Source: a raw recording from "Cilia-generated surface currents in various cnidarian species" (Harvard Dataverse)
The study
The authors film live cnidarians of many groups (corals, anemones, corallimorpharians, zoanthids, octocorals, hydrozoans, jellyfish and others) after applying a concentrated suspension of fluorescent beads, to trace any water movement along the body surface. There are usually three specimens or colonies per species, with no recorded treatments or controls.

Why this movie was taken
It is one recording of that survey, colony #1 of three of Cladocora cf. caespitosa, a colonial stony coral with polyps in tubular skeletal cups. The beads are 63-75 µm; when they were applied is not recorded. It is a single-view, magnified colour video under red fluorescence lighting. Beads are bright dots, clumps or clouds, and discs when out of focus. Neither cilia nor tissue is recorded as stained. Orientation is unknown; other objects may be substrate, dish or tools. Beads can also move by sinking, leftover flow from application or the animal's own movements, and can stick in mucus; whole-view shifts and focus or brightness changes can come from the camera or operator. 339 frames, 0.1001 s apart, 0.0 to 33.8 s (one frame in 3 kept), shrunk 4.5 times, dark margins cropped; about 16 µm per pixel (inferred).

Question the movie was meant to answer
Do beads move along the surface of this coral, and if so, where, in which direction and how fast?

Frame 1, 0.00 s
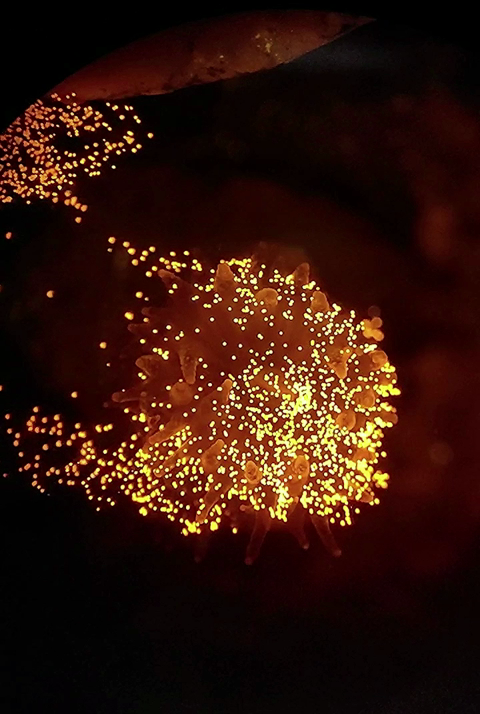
A single Cladocora polyp faces us, expanded from its skeletal cup, with a tentacle crown about 5 mm across around an oral disc of roughly 3-3.5 mm. The polyp is two epithelia separated by mesoglea, and the mouth in the disc opens into the gastrovascular cavity. Most stony corals carry cilia on the outer epithelium, thought to move particles toward or away from the mouth for feeding and cleaning, and in Porites they stir the diffusion layer through which the tissue exchanges oxygen (PMC7200650). The beads test whether this polyp makes such a current, and whether it runs toward the mouth, out to the rim or along the tentacles. At 63-75 µm they are heavy compared with a cilium, so they can also sink or stick in mucus.

At this moment the polyp is open and not withdrawn, despite its bead load. Beads already lie over much of the disc, sparser in one sector and crowded into a patch near its middle, possibly close to the mouth, which I cannot identify. Others pack between the tentacles at one side of the rim, while most tentacle tips look nearly bare. Beads beyond the polyp may be drifting or resting on nearby surfaces. This pattern could reflect ciliary transport or simply where the suspension landed; one frame cannot show direction or speed.

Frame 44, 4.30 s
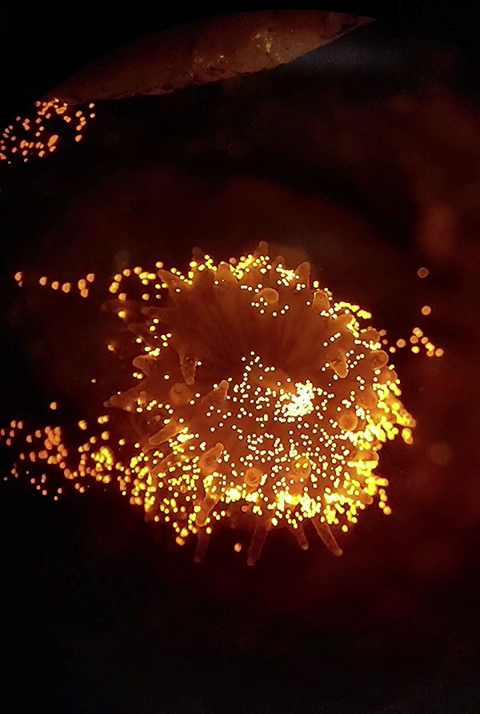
The polyp's oral disc is being swept outward, probably by cilia on its epidermis driving water and mucus from the disc toward the rim. One sector has gone from scattered beads to almost bare tissue with visible radial furrows, while beads gather among the tentacle bases around the rim. Beads on opposite parts of the disc move outward in opposite directions, typically at about 0.1 mm/s and at about 0.2 mm/s for the fastest tenth. That divergence on the tissue itself, with the tentacles and disc holding still, argues against a uniform drift, a camera shift or muscular contraction. Beads rolling down a domed disc could contribute.

The centre does the opposite. Beads on one side of the compact patch creep toward it at roughly 0.05-0.1 mm/s, while those on its other side leave for the rim, so the patch stays put and tightens. Local cilia or mucus could gather it; no swallowing is visible. Clearance is uneven, and many beads remain on the other half of the disc. Beyond the rim, beads drift away on opposite sides at about 0.15-0.35 mm/s, and a distant cloud moves too, so leftover flow from application is probably involved there.

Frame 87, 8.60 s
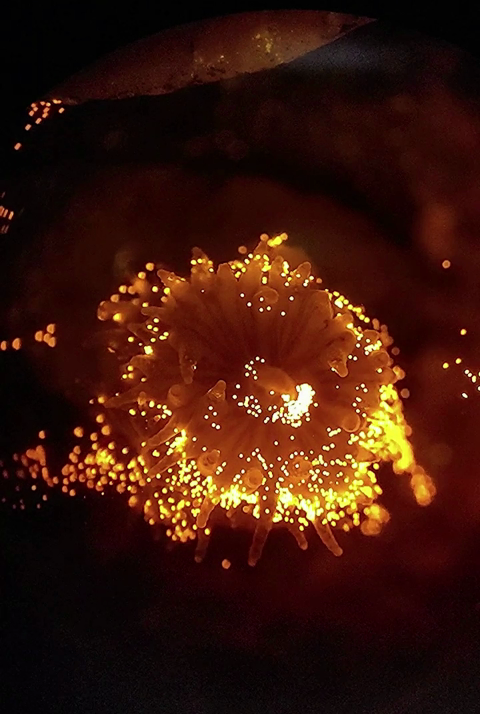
The polyp has now cleared much of the other half of its oral disc too, exposing radial furrows there and adding beads to the band among the tentacle bases; loose beads on the disc have fallen to less than half since 4.3 s. Clearance spreading around the disc while the tissue holds still strengthens the case for an outward surface current, probably ciliary, although beads could still be rolling down a dome.

The centre behaves differently. An elongated raised fold now shows beside the compact patch, probably the mouth. Most beads over the fold and along its lip travel toward the patch at about 0.1 mm/s, and several cross the fold's face to gather in a small clump at its edge. A small group at the far end of the fold barely moves. The mouth region therefore has its own transport, by cilia or sliding mucus, directed differently from the disc's. I cannot tell whether the clump lies on the lip or in the opening.

At one side of the rim, beads spill off as a cohesive strand whose tip advances about 0.3 mm/s, probably bound by mucus. Loose beads off opposite sides still separate, but also share a sideways drift, so sinking or background flow is contributing; their speed alone cannot be credited to cilia.

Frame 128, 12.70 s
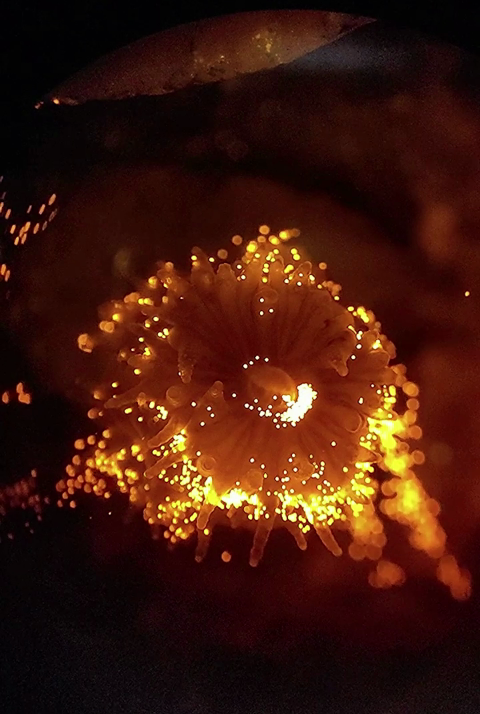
The polyp keeps exporting particles from its disc, and it is now shedding beads in bound masses. The strand at the rim lengthens into lumpy cords, and a second clump drifts off beside it. Such joint movement probably reflects mucus binding. The strand's tip advances about 0.35 mm/s, the second clump about 0.2 mm/s. Both blur as they leave, so they are changing depth, and drifting beads nearby share their general direction. Sinking or background flow therefore probably dominates once material leaves the tissue.

On the polyp itself, loose beads on the disc halve again, supporting outward transport. Beads still crowd the tentacle bases on one side, where export looks slower.

Around the presumed mouth, stragglers form an arc and stream along the lip toward the compact patch at about 0.1 mm/s, so mouth-edge transport feeds the patch. Not all stop there: several slip past its end and then shoot rimward across the disc, reaching 0.3-0.4 mm/s. The lip current probably meets the outward disc current at that point, so the patch both gains and loses beads. One bead creeps across the fold's face toward the clump at its edge; whether it lies over or within the opening is unclear.

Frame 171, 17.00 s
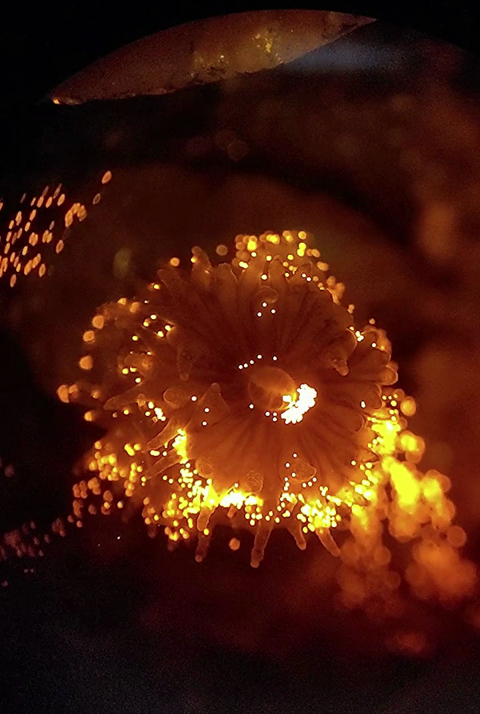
The polyp carries its remaining stragglers along two routes, around the lip and out across the disc, while the mouth itself holds its shape. The rounded, faintly striped bulge now visible is the same structure as the earlier fold: its upper outline has stayed about 0.37 mm from its centre, and the lower half shows because beads have left it. The stripes may be folds of the pharynx lining seen through translucent tissue. Along the near lip, beads reach the compact patch at about 0.1 mm/s and join it; one instead slips past its end and crosses the disc, reaching about 0.4 mm/s. Beads on the far lip hardly move. A bead on the bulge reaches the small clump inside its outline, but I cannot confirm ingestion.

Elsewhere on the disc, lone beads creep rimward at roughly 0.1 mm/s, so the surface current, or the beads' grip in mucus, varies strongly from place to place. Beyond the rim, the cords lose cohesion and fan into blurred clumps at about 0.2-0.4 mm/s, as weak mucus binding would allow.

Loose beads on the opposite flank no longer move away; they slide along it at about 0.1 mm/s, some edging back toward the polyp, while the distant cloud crosses at about 0.15 mm/s. Background flow dominates there, so separation off the rim is weak evidence for cilia.

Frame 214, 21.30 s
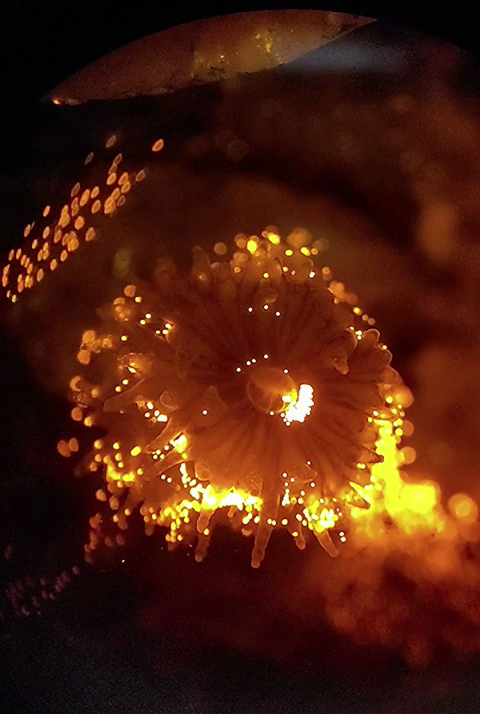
The polyp has cleared most of what its surface readily moves, and beads now travel mainly in the water around it. The lip still works, however. One straggler rounds the near lip toward the compact patch at about 0.08 mm/s, and the end bead of the far-lip chain leaves it and moves onto the mouth's edge toward the patch at about 0.06 mm/s. The rest of the chain shifts by about a bead's width or less, as mucus holding or near-still water there would allow. On the disc, some stragglers near a tentacle move into the bead clump at its base, while a neighbour barely shifts. The rounded mouth and compact patch are almost unchanged, with no ingestion visible.

Among the tentacles, some bead groups stay fixed, so the tentacle bases are probably retaining particles. Just outside, loose beads slide around the flank at about 0.15-0.2 mm/s, some passing behind tentacles. On the opposite side, the rim still feeds a tethered strand into a spreading, blurring mass, consistent with sinking mucus-bound material.

The distant cloud crosses obliquely in a different direction from the flank beads, so no single drift describes the surrounding water. Sinking, uneven residual flow and ciliary currents may all contribute.

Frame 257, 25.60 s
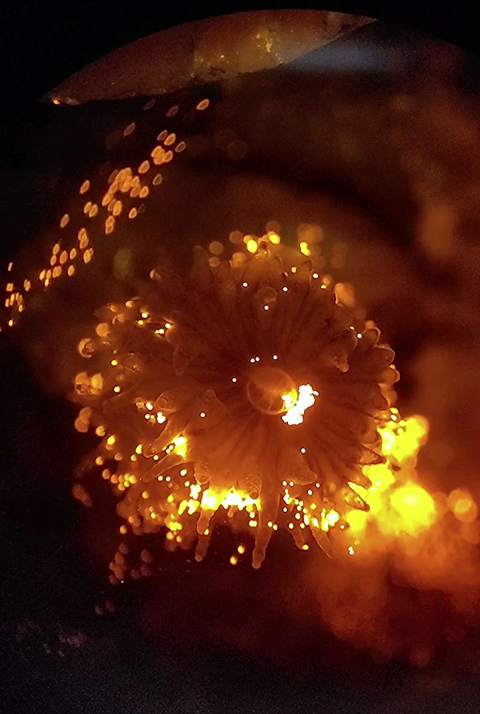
The polyp carries single beads both along its mouth and out to the tentacles. A straggler that had been rounding the lip reaches the edge of the compact patch, slips past it and turns rimward, speeding up to about 0.3 mm/s on the disc. Another crosses the upper face of the mouth at about 0.15 mm/s and stops at the small clump inside the mouth's outline. That is the closest approach to feeding so far, but one view cannot show whether it entered the opening or lies on the lip. On the opposite part of the disc, two beads advance rimward at about 0.1 mm/s while their neighbour stays put beside a tentacle. Movement in opposite directions is hard to explain by uniform drift and fits ciliary transport, though a domed disc could still help.

Along the far lip, beads creep apart around the mouth at about 0.03-0.04 mm/s, suggesting weak flow or mucus drag there. The mouth keeps its shape, and the patch becomes lumpier.

At the loaded rim, the bead mass splits into blurred clumps, so mucus cohesion is probably failing.

Two distant clouds separate as they pass opposite sides of the polyp, one at about 0.2-0.3 mm/s. Background water parting around the polyp may explain their differing drifts.

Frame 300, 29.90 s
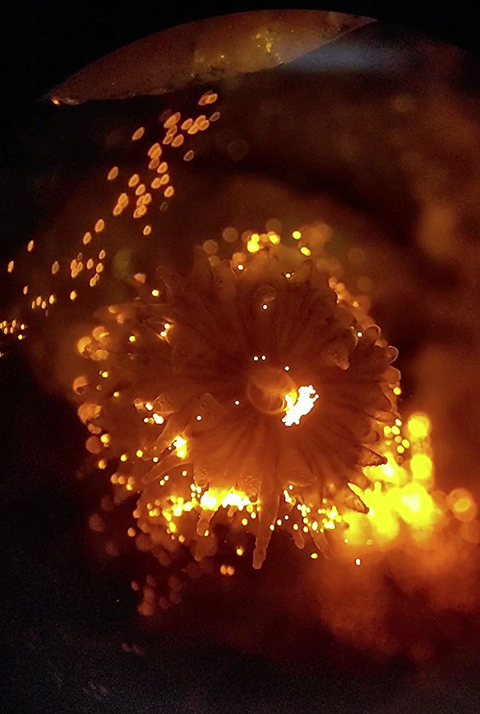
The polyp transports beads around its mouth as well as outward. On opposite sides of the rounded mouth, stragglers follow the lip in opposite directions, one at about 0.09 mm/s with its distance from the mouth almost constant, another at about 0.06 mm/s toward the compact patch. Cilia or moving mucus along the lip could do this, and it fits how the patch has been fed. No bead is seen entering the mouth, whose shape holds.

The bead freed past the patch crosses the rest of the disc at about 0.25 mm/s, disappears behind a tentacle, and probably re-emerges among the tentacle bases about a second later. Elsewhere near the tentacles, two beads advance rimward at only 0.05-0.07 mm/s while a neighbour stays put. Tissue transport is therefore patchy rather than uniformly slow, with local mucus adhesion probable.

In the water beyond the polyp, the distant bead stream moves at about 0.2-0.25 mm/s while beads on the opposite flank slide on another course, consistent with flow dividing around the polyp. At the loaded rim, the mass separates into rounder clumps, but one outer clump has not moved, so some shed material may have settled.

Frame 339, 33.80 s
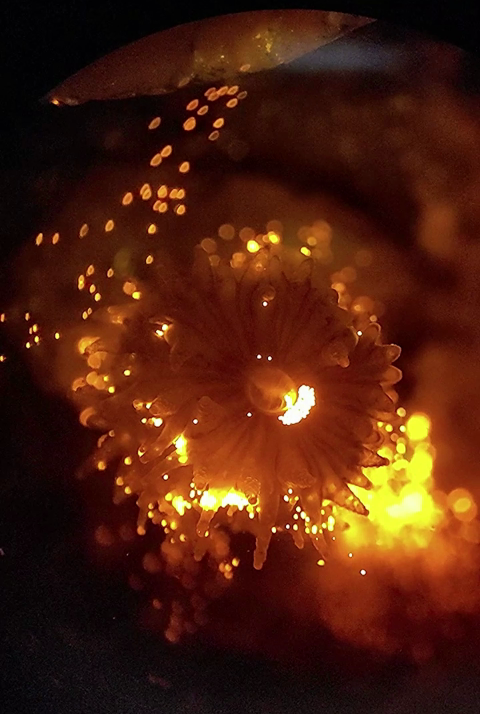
The polyp is gathering beads along its lip into the patch beside the presumed mouth. A bead left alone on the upper lip travels toward the patch at about 0.1 mm/s and merges with it, while one on the opposite lip keeps rounding the mouth toward the patch's other end at about 0.07 mm/s. This supports local inward transport by cilia or moving mucus, although the mouth does not open further and no bead is swallowed.

Farther out on the disc, the surface is nearly bare and idle: the few remaining stragglers creep at 0.02 mm/s or less, probably held by mucus. Outward sweeping therefore seems largely finished for the particles it could free.

The distant stream is shearing: its far side moves away at up to about 0.3 mm/s, while beads nearer the polyp turn toward its tentacles at about 0.1-0.15 mm/s. An eddy or replacement inflow could do this. The movie thus supports patchy surface transport, outward on the disc but lip-following and inward at the mouth, without proving that cilia drive it.

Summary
This Cladocora polyp moves particles outward across its oral disc, probably by epidermal cilia driving water and mucus, while moving beads around its mouth toward one collecting point. At 0.0 s, beads cover most of the disc. By 8.6 s loose beads on it have fallen to under a third (about 210 to 60 counted), radial furrows show, and beads band the tentacle bases. Because the tentacles and disc stay open and nearly still, muscular contraction is an unlikely cause. Throughout, beads on and beside the mouth travel along the lip toward a compact patch at its edge. Most stop there, but some slip past its end and shoot rimward. From 8.6 to 17.0 s, one side of the rim sheds beads as cohesive cords, probably mucus-bound, which blur and break up by 25.6 s. The mouth looks rounder as it is uncovered, but its outline holds. By 33.8 s the outer disc is nearly idle, bead groups remain among the tentacles, and the patch persists. No swallowing is confirmed. Off the tissue, sinking and uneven background flow govern bead movement.

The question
Yes for movement; its cause is not shown. On the disc, beads run from around the mouth outward to the tentacle bases, in opposite directions on opposite sides, at about 0.1 mm/s typically, 0.2 mm/s for the fastest tenth, and 0.3-0.4 mm/s in bursts for beads leaving the lip. Near-surface water over living black corals averages 0.27-0.34 mm/s (PMC13319206), so these speeds are plausible for cilia. At the mouth the direction differs: from 0.0 to 33.8 s beads follow the lip or cross the mouth toward the patch at about 0.05-0.15 mm/s. By 33.8 s the last disc stragglers move at 0.02 mm/s or less. Speeds rest on an inferred scale and a flattened view. The 0.15-0.4 mm/s motion off the polyp is not a surface speed. Cilia were not seen, and rolling down a domed disc could help the outward movement, though it explains the lip route less well.

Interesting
First, the polyp keeps a compact bead patch against one side of its mouth from 0.0 to 33.8 s while the disc clears, and lip transport keeps feeding it. The other two filmed colonies also keep a dense patch beside a mouth. The lip may have its own ciliary direction, or mucus may bind particles before ingestion or rejection. I am sure of the retention and the inward travel, unsure of the cause. Longer filming with food-coated and plain beads, plus a mucus stain, would help separate these.

Second, some beads cross the mouth's face and join a small clump inside its outline, one between 21.3 and 25.6 s. They may lie on the lip or in the opening; a single view cannot tell. Side-view or focus-stepped filming would.

Third, one side of the rim sheds cohesive cords while other tentacle bases retain beads. Mucus may be unevenly secreted, or gravity may choose the exit. I am sure of the asymmetry only; rotating the colony and labelling mucus would distinguish these.

